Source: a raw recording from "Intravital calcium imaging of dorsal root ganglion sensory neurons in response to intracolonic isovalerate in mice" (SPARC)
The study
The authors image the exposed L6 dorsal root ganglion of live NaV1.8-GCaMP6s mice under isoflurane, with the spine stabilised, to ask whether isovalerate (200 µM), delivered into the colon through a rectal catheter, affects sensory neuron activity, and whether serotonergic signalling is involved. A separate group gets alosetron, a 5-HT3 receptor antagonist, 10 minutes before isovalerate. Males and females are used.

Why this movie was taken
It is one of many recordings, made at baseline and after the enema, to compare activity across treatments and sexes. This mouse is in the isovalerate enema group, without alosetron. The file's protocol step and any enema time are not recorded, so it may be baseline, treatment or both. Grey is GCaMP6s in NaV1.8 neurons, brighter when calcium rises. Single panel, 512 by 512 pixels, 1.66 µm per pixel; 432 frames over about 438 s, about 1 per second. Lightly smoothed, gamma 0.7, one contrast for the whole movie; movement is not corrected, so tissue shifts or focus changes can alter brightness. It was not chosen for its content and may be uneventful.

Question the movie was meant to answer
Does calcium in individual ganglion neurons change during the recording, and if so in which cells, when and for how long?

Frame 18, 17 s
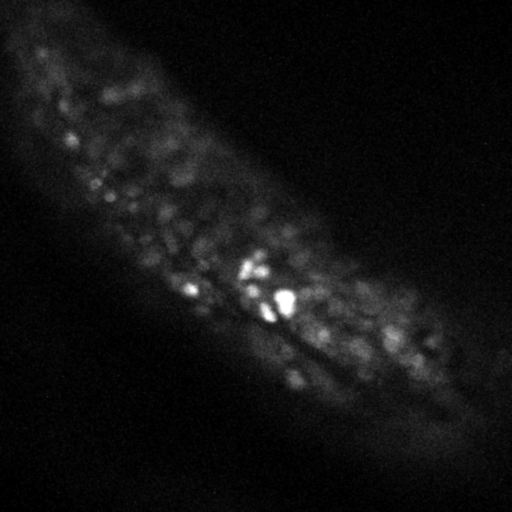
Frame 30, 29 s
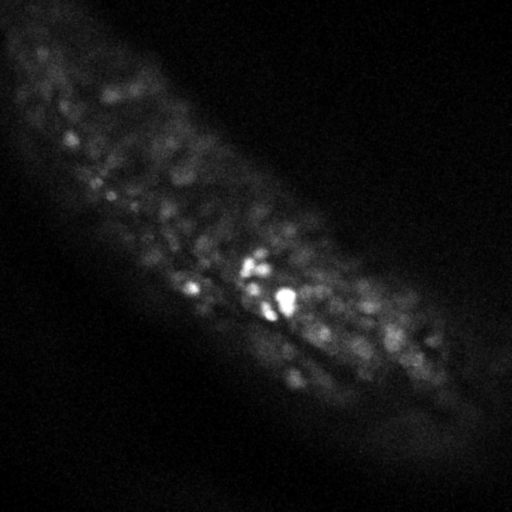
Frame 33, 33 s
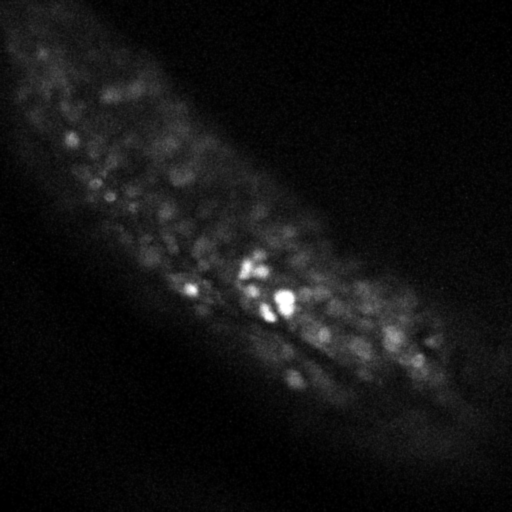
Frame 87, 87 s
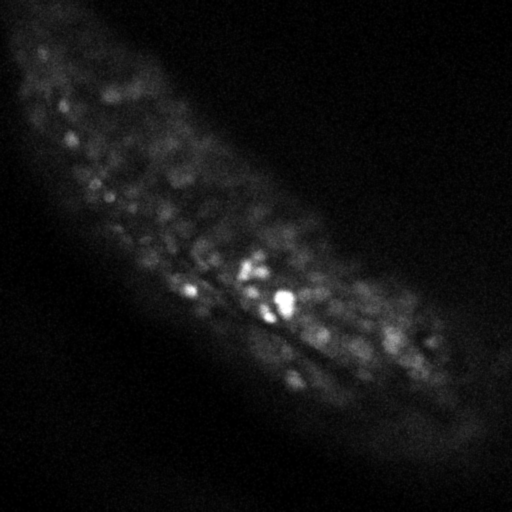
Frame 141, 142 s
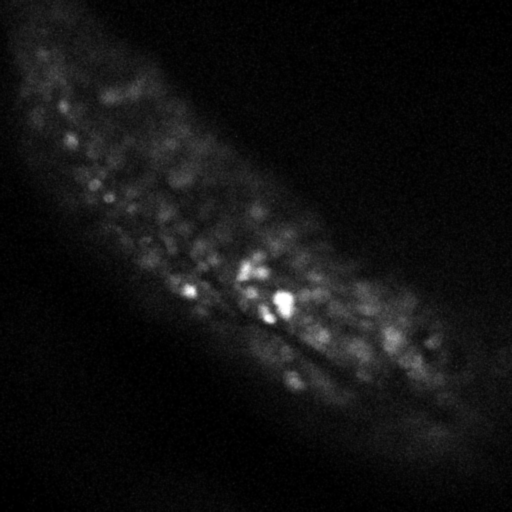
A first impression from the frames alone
One sensory neuron fires with a near-clockwork period of about 32 s. Seen (measured in the notes): 13 transients at 32 ± 3 s, with no comparable regularity in most other active cells; a soma at the same place in a second recording has a similar interval. The listed times suggest slight slowing, about 31 s apart up to 173 s and about 34 s apart from 231 s. Known: primary afferents are usually described as silent or irregular without stimulation. Inference: either a slow intrinsic membrane or calcium oscillator, or an ending driven by a slow pelvic organ or muscle rhythm.

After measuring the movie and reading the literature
One sensory neuron fires about every 32 seconds
In one living, anaesthetised mouse, one nerve cell in a sensory ganglion gave 24 brief calcium pulses over two recordings, about 32 seconds apart in both, while other active spots in that ganglion fired less regularly; what sets the timing was not tested.

The cause of this rhythm is untested: the dataset has no nerve block, voltage or organ pressure signal. What is seen is one cell in one mouse.

A dim neuron beyond the bright part of an L6 ganglion gave 13 calcium pulses over 438 s, mean interval 32.0 s, CV 0.10. The events are confined to one soma-sized patch. They are the same in raw, unregistered frames, and the smallest is 11 noise units against 3.1 for anything between events. Motion, sharpness and surrounding brightness do not change with them in 24 tests. Random firing with a 15 s dead time gave such regularity in 0 of 200,000 runs.

In the second recording of this ganglion the same soma fired 11 times, mean 32.4 s, CV 0.12. It is the most regular of 16 and then of 17 spots with enough events. No spot in four other mice has this period, though two of those mice had few active spots. Regularity is not unique: one weak spot in a female mouse has CV 0.11 at 55 s from 9 events, and a male spot 0.18 at 37 s.

Some measurements go against independence or a special mechanism. A place near the bright bodies tends to brighten 1-2 s before the pulses (p 0.042 in the main movie, 0.19 in the second), chosen after seeing the map. Pulse width, about 2 s, is ordinary for this ganglion, so it does not point to an internal source. At the lowest threshold noise peaks break the pattern. The suggested slowing is only a trend (p 0.07; 0.60 in the second recording).

I lean slightly, at 45%, to a self-paced afferent: intervals look like independent draws about a set mean, and 41 and 63 other spots show no significant joint lock. Twelve and ten intervals cannot exclude a jittery outside rhythm. An ending driven by a pelvic organ is nearly as likely, 40%: mouse bladder non-voiding contractions occur 1.4-1.5 times a minute and related micromotions go with pelvic afferent activity (PMC5947622). Colorectal afferents are a minority of L6 cells, so a missing partner is mild evidence only. Vessel movement is less likely.

The record mentions no rhythm; the probable paper was not openly readable. Ten searches found regular organ contractions with afferent bursts, and DRG firing described as predominantly irregular, but no single DRG soma in vivo with such intervals. The fact is solid; its cause and generality are not.

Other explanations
1. Ending driven by a slow bladder, colon or sphincter rhythm, about 40%. Untested. For: L6 ganglion; in a decerebrate perfused mouse, bladder non-voiding contractions run at 1.4-1.5 per min (about 40-43 s), and micromotions go with pelvic afferent activity (PMC5947622); isolated mouse bladder has regular pressure events at 5.8 per min (PMC11334713). Against: no second clearly locked spot; published periods differ and vary with preparation.
2. Vessel movement or tension acting on the soma, about 10%. For: vascular movement can precede DRG firing (PMC12140901). Against: that is in nerve-injured mice and clusters of cells; no event-locked motion, though small vessel changes would be missed at 1 frame/s and 1.66 µm per pixel.
3. Motion, focus or breathing aliased by the 1 Hz frame rate, under 2%. For: aliasing can create slow beats. Against: fast-rise slow-decay shape, soma footprint, same events in raw frames.
4. Chance regularity picked from many spots, under 3%. For: 55 scanned, and one unrelated spot also reached 0.11. Against: simulated p below 1 in 100,000 with a 15 s dead time (20 s dead time: 0.0002, which times 55 is about 0.01), and the same cell ranks first again in the second recording.

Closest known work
Nearest opened: PMC5947622 (passages): mouse bladder non-voiding contractions at 1.4-1.5/min; micromotions associated with pelvic afferent activity. Same: slow pelvic rhythm of similar scale. Differs: pressure and whole-nerve recording. Left as new: a single DRG soma in vivo with low-variability intervals near 32 s, held over two recordings.
PMC11334713 (passages): isolated mouse bladder pressure events at a regular 5.8/min, proposed to trigger afferent bursts; about three times faster.
PMC5739434 (passages): rat bladder fibres of the L6 dorsal root firing around transient pressure rises; no clock-like single-fibre interval in the passages.
PMC11017743 (passages): spontaneous DRG calcium transients in vivo with GCaMP6s and lidocaine block; no interval regularity in the passages.
PMC3425771 (passages): spontaneous DRG firing in rats, predominantly irregular; one bursting cell with regular membrane oscillations unrelated to its spikes.
PMC12140901 (passages): vessel motion and sporadic clustered firing after nerve injury.
PMC6513768 (passages): 90.8% of recorded colorectal afferents were in L6; they are under 10% of DRG neurons.
PMC3791392 (passages): stretched mouse colon endings fire at mean 2.8 s intervals.
PMC6674571 and PMC4810069: tried, not available.

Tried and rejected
Locked partners: main lowest p 0.056 of 41; Image2 lowest 0.0075 of 63, at (x 296, y 257); neither survives the number of spots. That spot retested in both movies with lags of up to 8 frames: p 0.20 and 0.16. The pixel beside it (x 290, y 260): p 0.042 and 0.19, leading by 1-2 s; a weak hint, chosen after the fact, not rejected outright.
Slowing: trend only. Strict external clock: residuals no smaller than a renewal process, low power. Brief pulse as evidence for an internal source: dropped, other cells have the same width. Motion, focus and brightness: nothing significant in 24 tests.
Cannot be tested: phase across the two recordings (clock times absent), effect of isovalerate (protocol step unknown), nerve block, organ pressure.
Processing: this is a single confocal plane as far as the record says, lightly smoothed in preparation. Projection, averaging or excerpting could not create pulses in one soma at these intervals; the 1 Hz frame rate hides spikes within a pulse, and out-of-focus light could merge two neighbouring cells into one spot.

